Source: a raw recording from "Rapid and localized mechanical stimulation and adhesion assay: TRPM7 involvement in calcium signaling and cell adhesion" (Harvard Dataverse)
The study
The authors vibrate soft gel beside human umbilical vein endothelial cells (HUVECs) with a glass probe and record intracellular calcium. One series varies gel coating (full, low or no fibronectin) to vary adhesion; another compares TRPM7 siRNA with non-targeting siRNA.

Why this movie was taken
It is one of many single-field recordings made to compare conditions, not picked as an example. Here the 20 kPa polyacrylamide gel has no crosslinker or fibronectin; no siRNA; 37 C. Left: DIC. Right: same field, YPet/ECFP ratio of the Cameleon sensor (higher = more calcium), log scale: blue <=1.5, cyan 2.0, green 2.7, yellow 3.7, red >=5. Brightness follows sensor fluorescence; colour in dim areas is unreliable. 40x widefield, about 0.4 µm per pixel (inferred). 15 uneven frames: every 30 s from 0 to 120 s, then 185, 191, 202, 213, 223, 235, 246, 276, 306 and 336 s. The stimulus (about 207 Hz, probe set 6 µm from the cell edge per the paper) fell between frames 5 and 6; it is not filmed and the probe position is not logged. Fluorescence is smoothed and background-subtracted, without bleach or drift correction.

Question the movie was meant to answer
Does the calcium ratio of a cell on uncoated gel differ before and after the vibration and, if so, where, when and by how much?

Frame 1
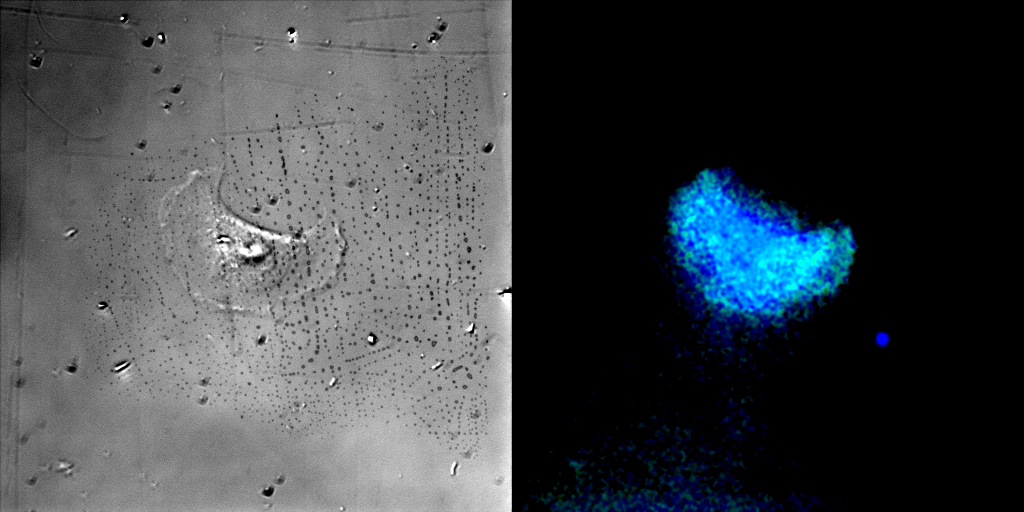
This is a single human endothelial cell at rest, keeping its cytosolic calcium low. PMCA and SERCA pumps normally hold endothelial calcium near 100 nM, against millimolar calcium outside and a large store in the endoplasmic reticulum. Opening plasma-membrane channels, or IP3 receptors on the store, can therefore raise it within seconds. Cameleon reports this because calcium-bound calmodulin folds onto its partner peptide, bringing ECFP and YPet together and raising the ratio.

The ratio sits around 1.7 to 2 through the well-lit cell body, with no hot spot or wave. One lobe reads slightly higher, which could be a real regional difference or uneven background; the speckled higher values at the thin rim come from too little sensor to trust.

The cell has spread despite the uncoated gel: a thin lamella fans out around a thick, granular centre, and one margin is a smooth concave arc, probably pulled taut by contractile actin between two anchored ends. Serum proteins or matrix the cell secreted itself may provide that grip.

The experiment asks whether vibrating the gel can open a calcium pathway when deliberate integrin attachment is missing, with TRPM7 a candidate channel elsewhere in the study. These first frames set the baseline.

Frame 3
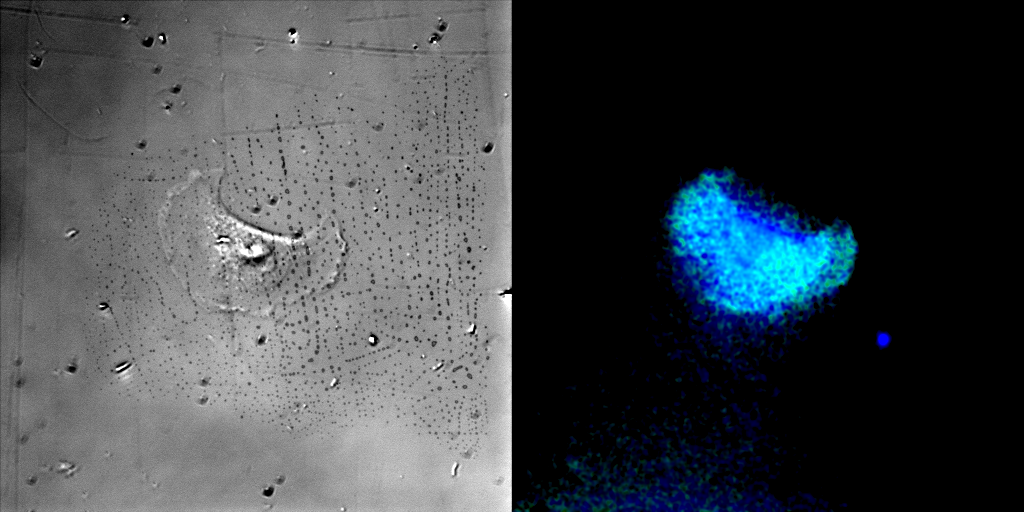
The unstimulated cell still holds its calcium near rest, with influx and leak apparently balanced by pumping. This is the third exposure, about 60 s on the recording's uneven schedule, and most of the well-lit body still reads roughly 1.7 to 2. The lower body and the lobe look marginally higher than at the start, but no wave front or hot spot appears. A rise this small could be slight calcium drift, or unequal fading of the two fluorophores.

The lobe stays slightly higher than the centre in all three exposures, so random noise is an unlikely cause, though uneven background or optical path could still produce it. The low strip beside the concave margin weakens and returns, and is probably edge misalignment rather than a calcium microdomain.

The lamella and taut concave margin hold their outline, so the cell's grip and contractile tension seem balanced too. With samples this sparse, a brief calcium spike between exposures could be missed.

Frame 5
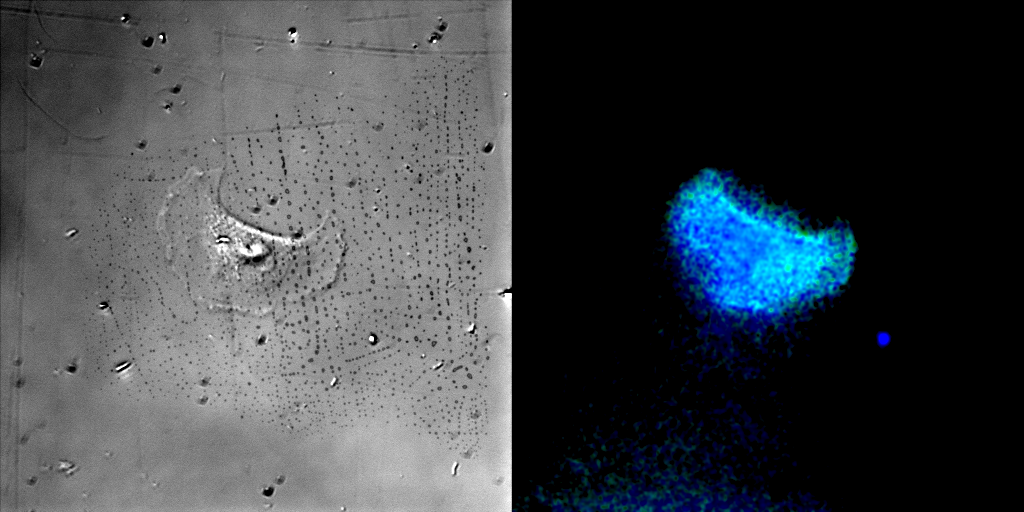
The cell ends its unstimulated period with calcium still near rest: this is the fifth exposure, about 120 s on the recording's schedule and the last before the vibration. The slight rise noted earlier has gone, with the centre back near 1.75 to 1.8 and the side toward the lobe still a little higher, near 1.8 to 1.9. Steady unequal fading of the fluorophores would not reverse like this, so a small wobble in calcium or in the measurement now seems likelier than drift.

The strip along the concave margin swings from low to high, then partly fades, while the body barely changes. Channels in a taut membrane could in principle make such a local signal, but the thin, edge-hugging strip and its reversal still favour slight cell or image misregistration.

The lamella and concave arc keep their outline, so adhesion and tension appear steady. A stimulus response must therefore clearly exceed this wobble, preferably across the well-lit body.

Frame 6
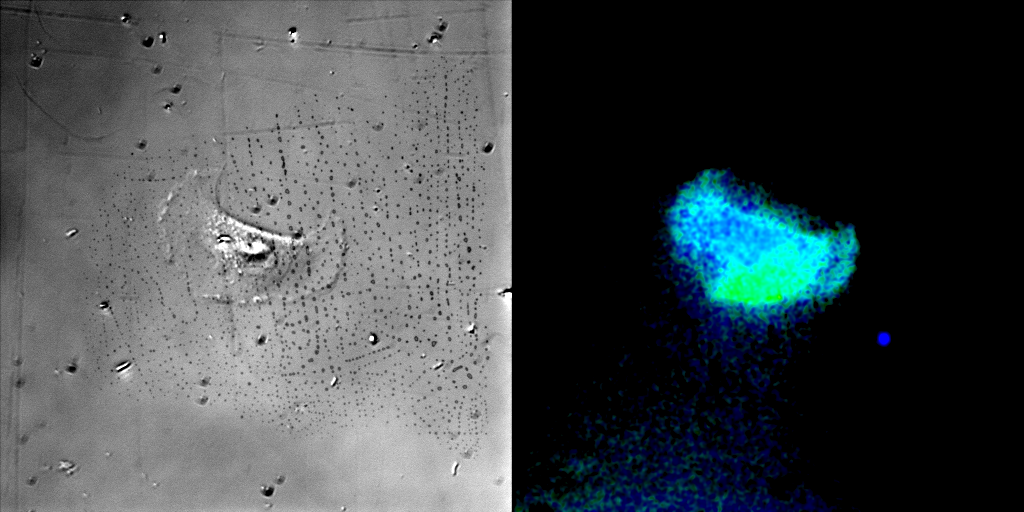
The cell now holds more calcium along its convex side, and the lamella on that same side has pulled back, in the first exposure after the vibration (about 185 s on the recording's schedule). The ratio there rises from about 1.8 to 1.9 to about 2.2 to 2.4, highest just inside the margin. The centre and upper lobe gain only about 0.1, to roughly 1.9 and 1.95.

Such a gradient probably means local entry through mechanically opened channels, with pumps and buffers limiting its spread. In similarly vibrated HUVECs on fibronectin gels, chelating outside calcium abolished most responses, while emptying the store or blocking phospholipase C left mainly local ones (PMC3203865). TRPM7 is a candidate, but this cell cannot identify it.

The lower margin of the lamella lies about 4 to 5 µm closer to the cell body than at 120 s, after staying nearly still at rest. Calcium-driven myosin contraction on a weakly held lamella could do this, since small local calcium pulses can activate myosin light chain kinase (PMC4421034); so could mechanical dislodging by the probe. Both changes fell in the unfilmed gap, so their order is unknown. A shift between emission channels is an unlikely cause of the patch, because the opposite edge does not drop.

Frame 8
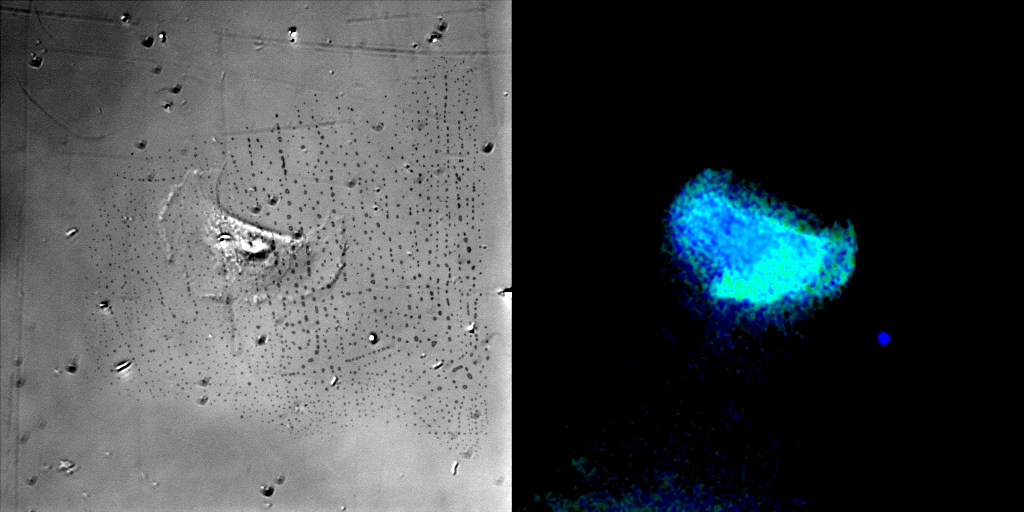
The cell is now clearing the calcium signal on its convex side, so the exposure just after vibration caught a response already receding, or at its peak, rather than the start of a wave. Over about 17 s on the recording's schedule (185 to 202 s), the patch falls from roughly 2.2 to 2.4 to about 2.05 to 2.15, losing some 40 to 50% of its rise. No front enters the centre, which stays near 1.85, and the upper lobe slips to about the same value.

PMCA, SERCA and sodium-calcium exchange probably now outpace a shrinking influx or release. The patch keeps much the same inner boundary, which suggests continuing weak local entry, slow buffered diffusion, or a fixed difference in thickness or optical background. The faint haze outside the cell fades too, but it reads only about 1.5 to 1.6, so adding or losing it cannot easily explain the higher ratio.

The pulled-back lower margin of the lamella holds its new position and does not re-extend as calcium falls. The sensor-lit area shrinks by about 4%, which could be further thinning, the fading haze or bleaching.

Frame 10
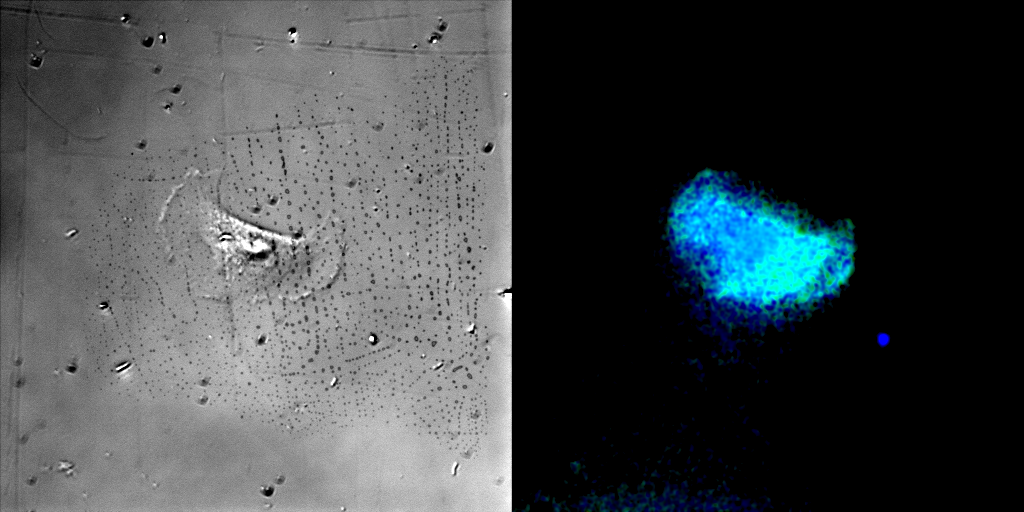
The cell keeps returning toward rest, and its calcium gradient is flattening from the convex side down. From 202 to 223 s on the recording's schedule, the patch falls to about 1.9 to 2.0, after a brief plateau at 213 s, while the centre stays near 1.85. The inner boundary, still clear at 202 s, is now a soft slope. The patch overall falls more slowly than just after the vibration, as expected when pumps work on a shrinking excess.

The softening probably means that entry or release has largely ended and the excess is being removed. Mixing into the rest of the cytosol may contribute, but the centre does not measurably rise, so this cell gives no direct sign of it. The outside haze also fades further.

The lamella on the stretch of convex margin between the patch and the upper lobe is drawing inward: the sensor-lit edge there moves about 2 µm toward the body, and a faint curved edge begins to show in DIC beside the granular centre. Local loss of grip under continuing contractile tension is a likely reason, though neither adhesion nor myosin is labelled.

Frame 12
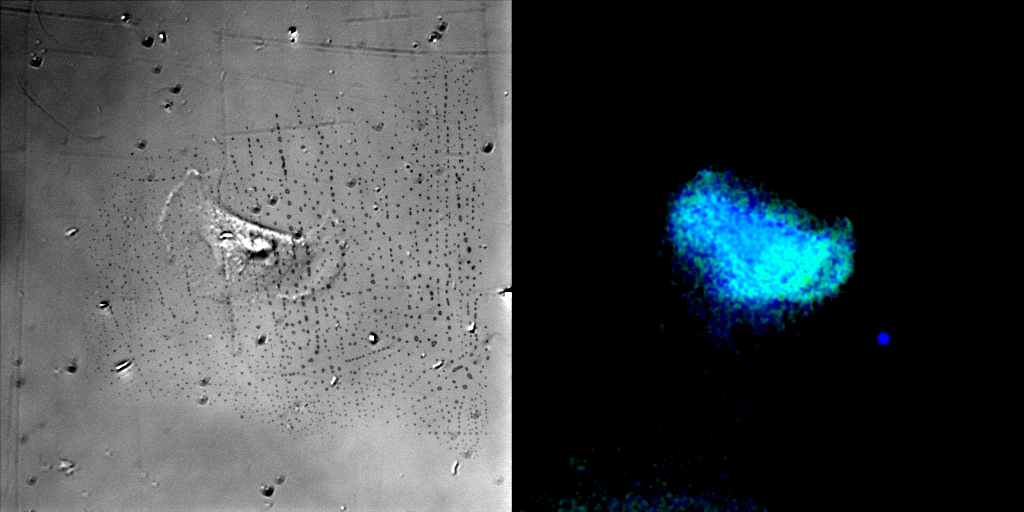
The cell is now pulling in part of its lamella while its calcium sits close to rest. Between the convex side and the upper lobe, a smooth, inward-curving edge forms beside the granular centre, and the sensor-lit margin moves inward by up to about 3.5 µm from 223 to 246 s on the recording's schedule. The old outer margin there and along the nearby lower edge fades in DIC, while the far lobe's edge stays within about 1 µm. Because the sensor and DIC change at the same place, local retraction or strong thinning is likelier than refocusing. As contacts let go, contractile actin probably draws the free edge into an arc between the remaining anchors.

The well-lit convex side reads about 1.95 to 2.0 and the centre about 1.85. These values barely change, so there is no renewed entry or second release to accompany the shape change.

This plateau suggests that pumping and leak have nearly rebalanced. The remaining difference is probably mostly the regional offset present before vibration, although a small residual calcium excess cannot be excluded.

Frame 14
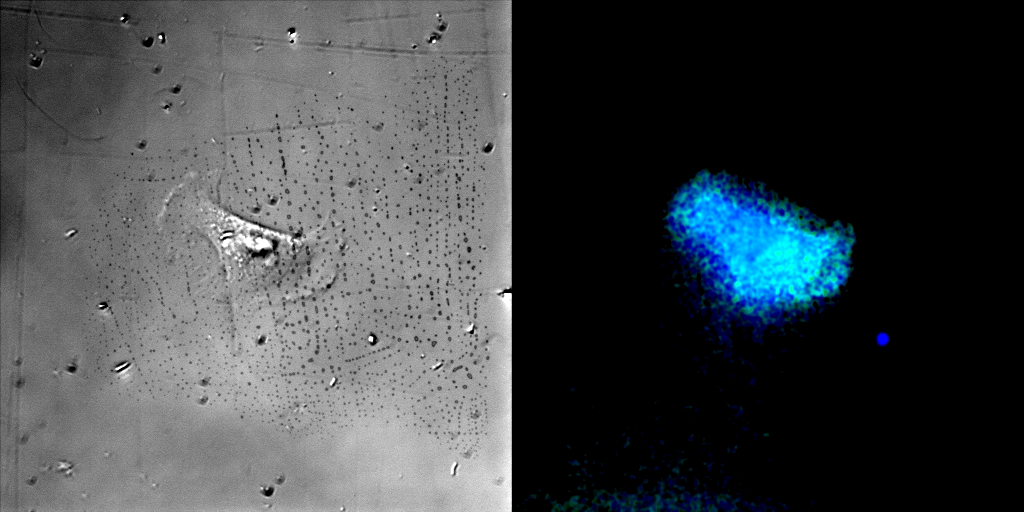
The cell continues to retract the lamella between its convex side and upper lobe, although calcium is almost back to rest. The new inward-curving margin becomes sharp beside the granular centre, and the sensor-lit edge draws in by about 1 to 4 µm from 246 to 306 s on the recording's schedule. Faint streaks remain on the gel beyond it, probably retraction fibres still tethered to old contacts. The original concave arc also straightens slightly, so tension is probably being redistributed across the cell and not simply held.

The well-lit convex side eases to about 1.9 to 2.0 and the centre holds near 1.85, while the lobe at the end of the concave arc slips to about 1.8. What remains is close to the regional difference before vibration. Retraction therefore outlasts most of the calcium signal, as it would if contacts, once lost, were slow to re-form; a cause independent of calcium remains possible.

At 276 s a thin strip along the concave margin rises, then is gone by 306 s, with no spread into the body. A similar strip came and went before vibration, so edge misregistration remains likelier than a delayed response of the taut membrane.

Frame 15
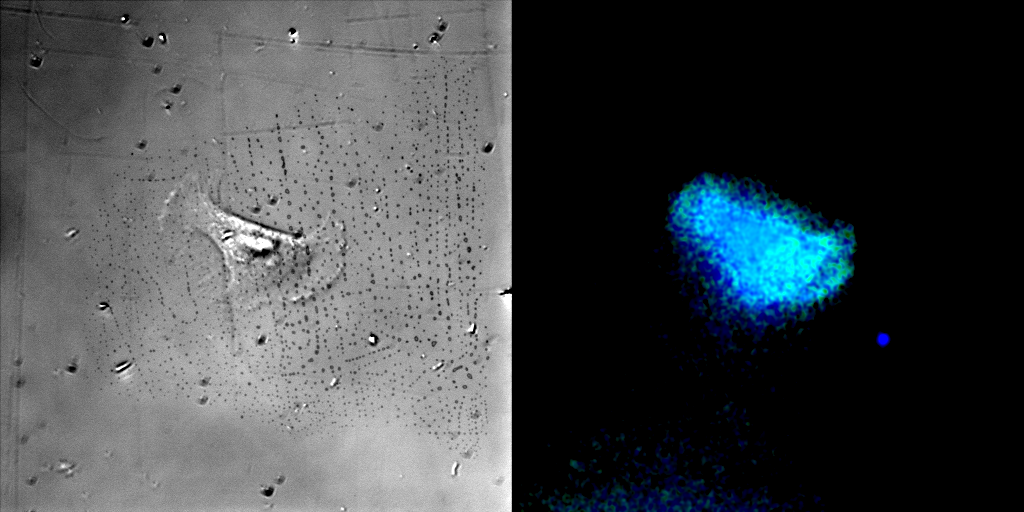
The cell stays near its resting calcium level while its shape keeps changing. From 306 to 336 s on the recording's schedule, the new margin between the convex side and the upper lobe bites deeper, by up to about 3.5 µm in 30 s. Streaks that are probably retraction fibres lie outside it, and the upper lobe is now joined to the body by a narrower, strand-like bridge. The lamella on the other side of the cell keeps its place, so grip is lost locally, not everywhere.

The convex side reads about 1.9 to 2.0 and the centre about 1.85. The lobe at the end of the concave arc returns to about 1.9. These shifts are within the resting wobble, so there is no second calcium response.

Overall, the convex side rose by about 0.35 to 0.6 ratio units at 185 s, lost 40 to 50% of that within 17 s and settled near baseline over the next two minutes. The sensor-lit area ended about 10% smaller than at 120 s. Brief local entry fits the calcium signal, and contraction against weak adhesion fits the retraction, but neither cause is shown by one cell with an unfilmed stimulus.

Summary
A resting endothelial cell holds cytosolic calcium low because pumps match leak, so brief entry or store release shows up as a rise that the pumps then clear. Times here follow the recording's schedule. From 0 to 120 s the ratio stayed near 1.7 to 2, slightly higher toward one lobe. At 185 s, the first exposure after vibration, the convex side read about 2.2 to 2.4, while the centre and upper lobe gained only about 0.1. By 202 s the patch had fallen to about 2.05 to 2.15, and from 246 to 336 s the well-lit convex side stayed near 1.9 to 2.0, close to rest.

The cell also retracted. Between 120 and 185 s the lower margin of its lamella moved in by about 4 to 5 µm, on the side where calcium rose. From about 223 s a new inward-curving margin formed between that side and the upper lobe and deepened until the end, probably leaving retraction fibres. The sensor-lit area ended about 10% smaller. Brief local entry followed by pumping fits the calcium signal, and contraction against weak grip fits the retraction, but no molecule was identified.

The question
Partly answered. The ratio differed after vibration, mainly along the convex side, by about 0.35 to 0.6 units (roughly 20 to 33%) at 185 s, compared with a resting wobble of about 0.1 in the same places. The centre and upper lobe rose by only 0.1 to 0.13, just above their wobble. About 40 to 50% of the rise was gone by 202 s (shown above, labelled 168 s), and the ratio was near baseline between 246 and 306 s (labelled 264 and 312 s). The centre stayed about 0.1 above its starting value, which could be unequal fading or a small residual excess. The 120 s exposure (labelled 96 s) is the last comparison before stimulation.

Onset and true peak fall in the unfilmed gap from 120 to 185 s. Values are read from a colour scale. The haze outside the cell changed too, but its low ratio makes it a poor explanation for the patch. Without the probe position or a sham control, neither cause nor mechanism is settled.

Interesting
The response is local. In similarly vibrated HUVECs on fibronectin gels, most responses were global, needed outside calcium, and became mainly local when the store or phospholipase C was blocked (PMC3203865). This cell may have had entry with little relay from the store. The hottest region in two other recordings of this dataset lies on the same side of the field, so the probe probably came from there. Confidence is moderate for the local pattern and low for its cause. Moving the probe around the cell, with and without EGTA or thapsigargin, would test it.

Retraction began by the first exposure after vibration, on the side where calcium rose, and continued after most of the calcium had cleared. Small local calcium pulses can activate myosin light chain kinase and drive retraction (PMC4421034), but the probe could also have dislodged the lamella directly. Another uncoated cell in the dataset, with a stronger local calcium rise, lost its lamella on the responding side and then rounded up, while a fully coated cell with a strong rise kept its area. Confidence is high for the retraction and low for its cause. LifeAct and paxillin imaging in vibrated and sham cells, with and without ML-7 or calcium chelation, would separate these.

The cell stays partly spread without added fibronectin or crosslinker. It may use serum proteins, its own matrix or weak nonspecific contact. Confidence is high for the spreading and low for the attachment. Fibronectin staining, integrin-blocking antibodies and traction microscopy would show whether integrins carry force here.

